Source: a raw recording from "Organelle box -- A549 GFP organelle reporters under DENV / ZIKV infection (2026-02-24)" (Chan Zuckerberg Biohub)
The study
Live A549 human lung adenocarcinoma cells, each well carrying one GFP-tagged organelle marker, were imaged in 3D every 6 h on a spinning-disk confocal, in two uninfected wells, a dengue-virus well and a Zika-virus well. The collection allows organelles to be compared across these conditions.

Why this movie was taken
It is one of 9 fields from the dengue well (C4) with the ATG101 marker, not chosen for what it shows. Left panel: GFP-tagged ATG101, a marker for autophagosome formation sites, as a maximum projection that may not span the cells' whole depth; gamma 0.7, fixed contrast, brightest parts may saturate. Right panel: label-free phase of the same field, one plane, reconstructed from brightfield. 0.352 µm per pixel. Four frames, at 0, 6, 12 and 18 h after the first; filming began a few hours after virus was added, dose not given. No channel reports which cells are infected. Cells can move, divide or detach unseen between frames. No correction for bleaching, drift or focus was added. Fields of one well may overlap and are not independent replicates.

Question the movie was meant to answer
In a well given dengue virus, do the amount and distribution of the ATG101 signal, and the shape, number and state of the cells, change over 18 h, and if so how?

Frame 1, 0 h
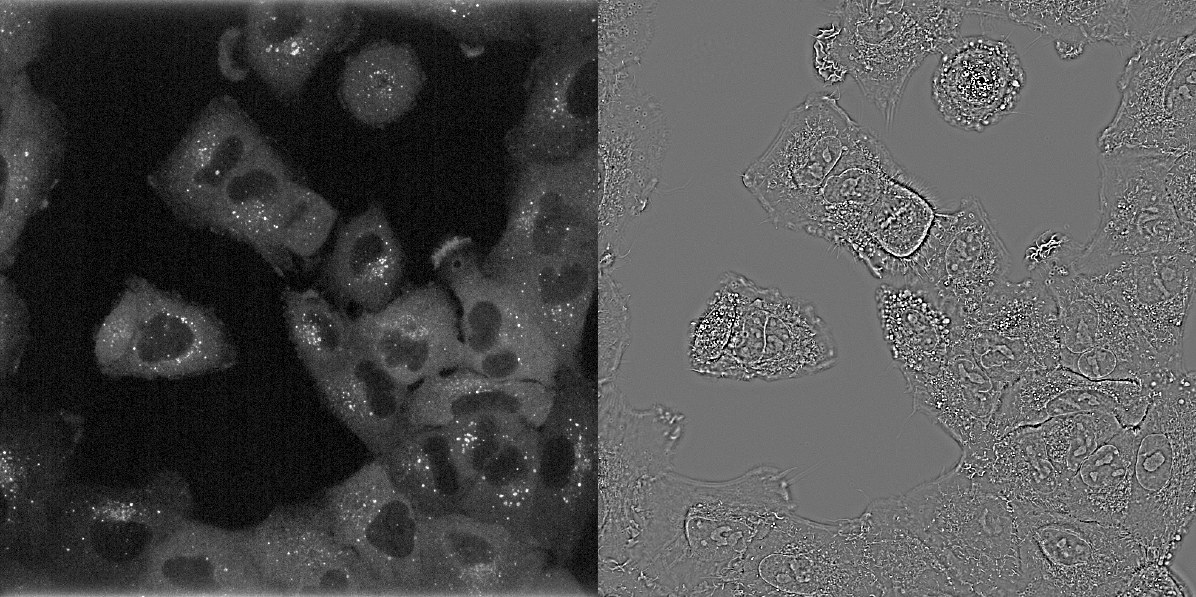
These A549 lung epithelial cells carry GFP-tagged ATG101, a subunit of the ULK1 complex with ULK1, ATG13 and FIP200. In other work, ATG101 stabilises ATG13 and helps recruit the machinery that builds autophagosomes, usually beside the ER. Most of the complex idles in the cytosol; when nutrient or stress signals activate it, it gathers briefly into puncta. Dengue replicates on remodelled ER membranes and is reported both to exploit autophagy and to restrain parts of it, so the signal could move either way.

At this first time point the cells look largely healthy, spread in islands with open substrate over about 30% of the field. ATG101 forms a cytosolic haze that is low in most nuclei, plus bright puncta clustered beside the nucleus and, in one isolated unit, strung around two abutting nuclei. Puncta number varies between neighbours, suggesting uneven basal autophagy, although some spots may be tagged protein in lysosomes or aggregates. The population is still cycling: one rounded cell at the end of a small group holds a metaphase-like chromosome plate, which excludes ATG101 as a dark bar. Another isolated, granular round cell could be dividing, loosely attached or dying. Nothing here identifies infected cells, and with virus already added hours earlier, this is not an uninfected baseline.

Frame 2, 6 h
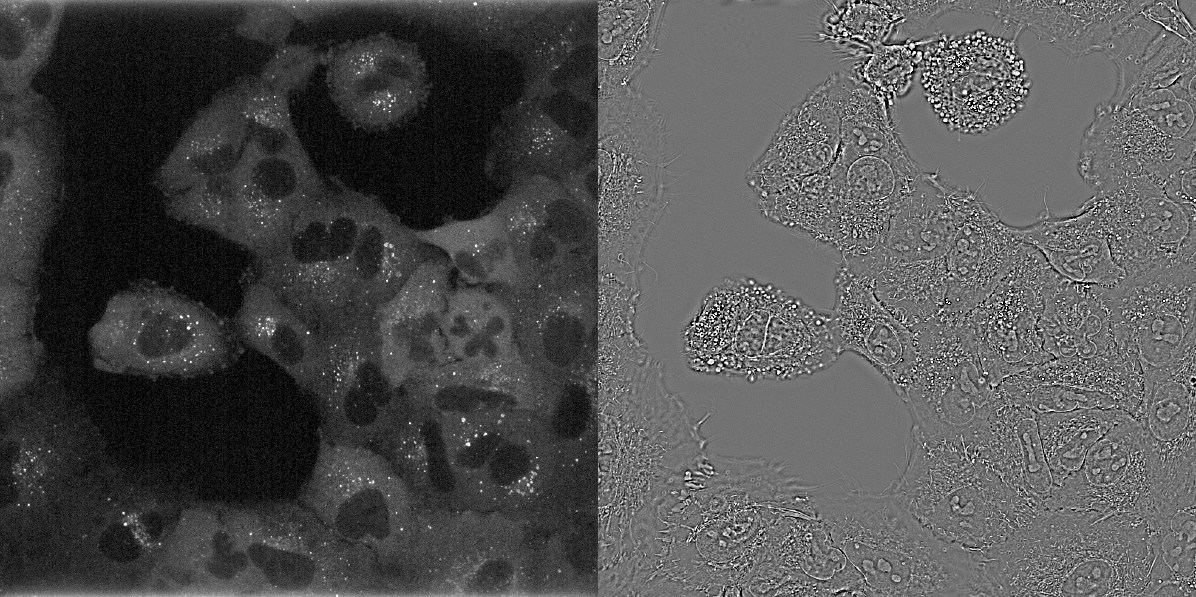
The islands are closing up: A549 cells have spread and moved into the gaps, cutting open substrate from about 30% to 21% of the field, so the small group now joins the main sheet. The metaphase plate is gone and its cell is no longer rounded, so it probably finished dividing; a pair of abutting nuclei where it lay may be the daughters.

ATG101 still forms a cytosolic haze with juxtanuclear puncta, and puncta per unit of cell area are unchanged. Low in the sheet, two neighbouring cells, probably sisters, keep large, bright clusters on their outer sides. ATG13 puncta of the same complex last about 3 min [PMC7138195], so this suggests repeated assembly at favoured sites, or longer-lived lysosomal or aggregated protein.

The round granular cell now shows two ATG101-poor nuclei, each with a cluster on its outer side: a binucleate cell or newly divided pair still loosely attached. Beside it, a spread cell with bright puncta has been replaced by two compact bodies with retraction fibres and few puncta, perhaps fresh daughters. Within the sheet, a cell shows several ATG101-poor lobes, some outlined like small nuclei, near where a cell with two unequal nuclei lay; faulty division is plausible. None of these changes can be assigned to dengue.

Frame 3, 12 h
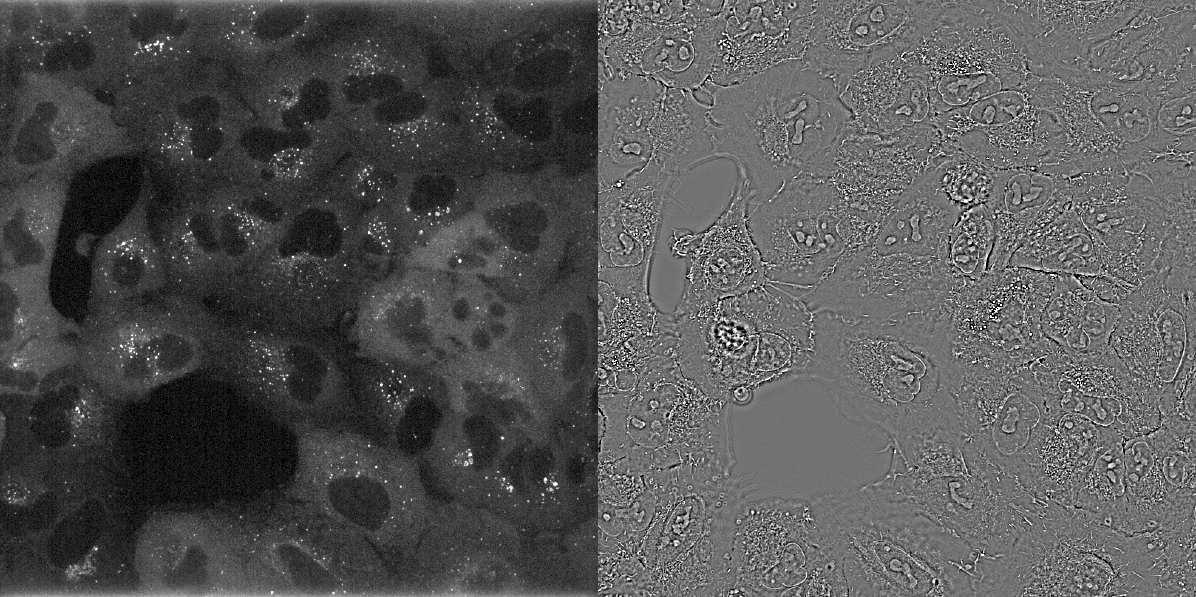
The A549 sheet is still growing and closing its gaps, with no widespread cytopathic effect: flat cells have cut open substrate from about 21% to 5% of the field, leaving two smooth-edged holes. Migration, spreading and probably division all contribute.

The isolated granular unit has probably flattened and joined its neighbours; a cell in its place still shows a seam between abutting nuclei. If it is the same one, its ATG101 puncta have gathered from around the nuclei to one side, over a compact patch of refractile granules. The round binucleate cell or pair has probably respread: at its site two flat, adjoining nuclei carry puncta clusters on their outer sides, as they did at 6 h. This favours a living cell that was slow to attach over a dying one.

Juxtanuclear ATG101 clusters are conspicuous in many cells. The field holds about a third more puncta, but puncta per unit of cell area have barely changed, so more cells, not stronger initiation per cell, explain most of the rise. Large bright clusters low in the sheet persist, now beside three nuclei in neighbouring cells, favouring long-lived deposits or repeatedly used sites. The cell with several ATG101-poor lobes also survives, its lobes rounder and more separate; envelope-like outlines and nucleolus-like bodies make small nuclei likelier than vacuoles.

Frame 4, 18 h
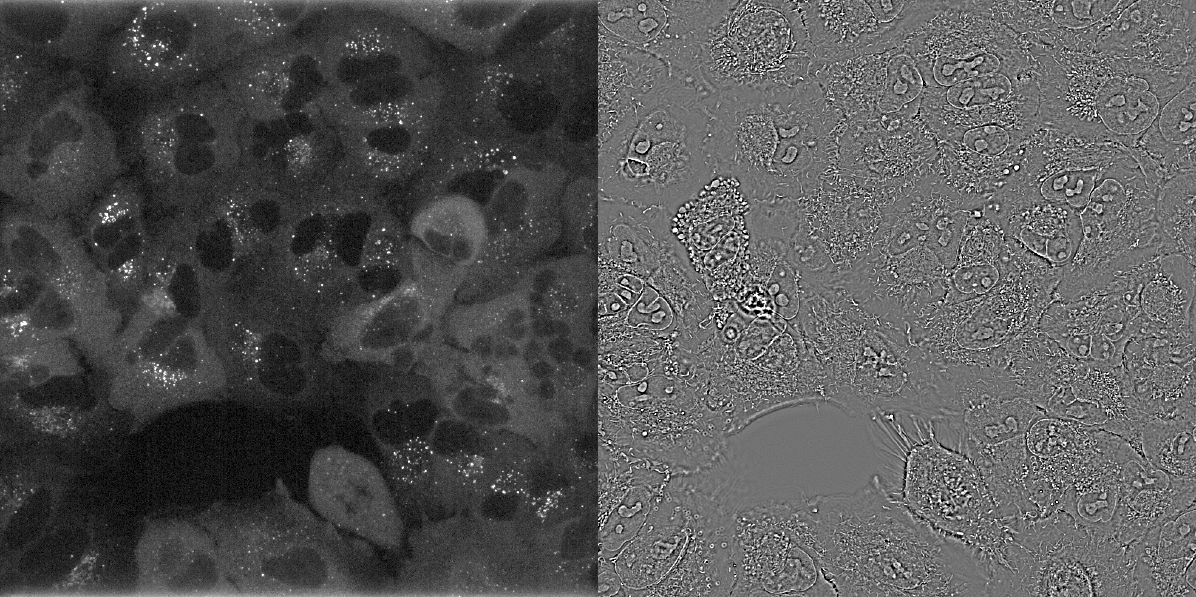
The A549 sheet is nearly continuous: flat cells have covered the upper hole, although the lower one has changed shape rather than clearly shrunk. Its far rim has advanced, but a cell at its side has pulled in and uncovered substrate.

That cell, trailing retraction fibres, is probably entering mitosis. At 12 h the cell there had a large ATG101-poor nucleus ringed by puncta; now only small ragged patches exclude ATG101, no nuclear outline shows, and few puncta remain. This fits prometaphase, with the nuclear envelope open and condensed chromosomes excluding the complex. Autophagosome initiation is reported to be repressed in mitosis [PMC7138195], though a thicker, brighter cell could also mask puncta. Another compact, bright cell higher in the sheet retains two outlined nuclear profiles.

Where the upper hole closed, a compact, strongly granular cell carries dense ATG101 clusters on opposite sides of two nuclei. The cell there at 12 h showed one nucleus, so recent division is plausible. Below it, most puncta lie across two abutting nuclei from the refractile granules, but a diffuse ATG101 patch still coincides with the granules, perhaps protein trapped in vacuoles or a cell remnant. The multilobed cell probably persists, and a neighbour now shows many rounded lobes.

Over 18 h, ATG101 shows no clear field-wide shift, and nothing observed is specific to dengue.

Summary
ATG101 belongs to the ULK1 complex, which is known to wait in the cytosol and gather into puncta where autophagosomes begin. In these A549 cells it formed a cytosolic haze, low in most interphase nuclei, plus mainly juxtanuclear puncta that varied between neighbours throughout.

The clearest change was growth of the sheet. Open substrate fell from about 30% of the field at 0 h to 21%, 5% and 3%; islands joined by 6 h, two holes remained at 12 h and the lower one at 18 h, reshaped by a retracting cell. Spreading and migration closed the space, probably helped by division: a metaphase-like plate at 0 h was gone by 6 h, and a cell at 18 h was probably in prometaphase.

Total puncta rose with cell cover, but puncta per unit of cell area stayed level. A rounded granular cell at 0 h showed two nuclei at 6 h and probably flattened into the sheet by 12 h, arguing against death. At 18 h a few cells were compact, either granular with clustered puncta or bright with diffuse ATG101, but the sheet stayed largely intact.

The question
Partly. Cell cover, and apparently cell number, rose from 0 to 18 h, and most cells became flat members of a near-continuous sheet without widespread cytopathic effect. ATG101 stayed cytosolic and punctate: puncta density was nearly the same at all four times and the typical haze did not dim. Three uninfected fields from other wells also filled in, with puncta density level or slightly falling, and contained beaded, mitotic and lobed-nucleus cells like these. So nothing here is visibly specific to dengue. The movie cannot exclude a dengue effect: infection is unmarked, filming began after virus was added, crowding changed too, and puncta were not counted cell by cell. In knockout cells elsewhere, dengue grew without ULK1 [PMC6334974], so a steady ATG101 signal would not show that cells are uninfected.

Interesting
1. One cell showed several ATG101-poor lobes at 6 and 12 h, and probably at 18 h, when a neighbour also had many. Envelope-like outlines and nucleolus-like bodies suggest fragmented nuclei, perhaps from faulty division; a cell with two unequal nuclei lay nearby at 0 h. Similar cells occur in uninfected fields. Confidence is moderate for small nuclei, low for cause. A DNA stain, a lamin marker and imaging every few minutes would decide.

2. Large, bright puncta stayed on the outer sides of neighbouring, perhaps sister, cells low in the sheet from 0 to 12 h, and probably to 18 h. Since ATG13 puncta of the same complex last about 3 min [PMC7138195], these may be reused sites or lysosomal or aggregated protein. Confidence is moderate that they recur there, low on identity. Fast imaging with FIP200, LC3 and LAMP1 would separate these.

3. The cell that rounded between 12 and 18 h apparently lost both its nuclear outline and most of its puncta, and the metaphase-like cell at 0 h also had few. Mitotic repression of autophagosome initiation would explain this, but thickness and masking could contribute. It does not extend to bright cells in general: brighter regions of the sheet did not hold fewer puncta. Confidence is moderate for mitosis, low for mechanism. A DNA stain with volume-normalised puncta counts through division would test it.

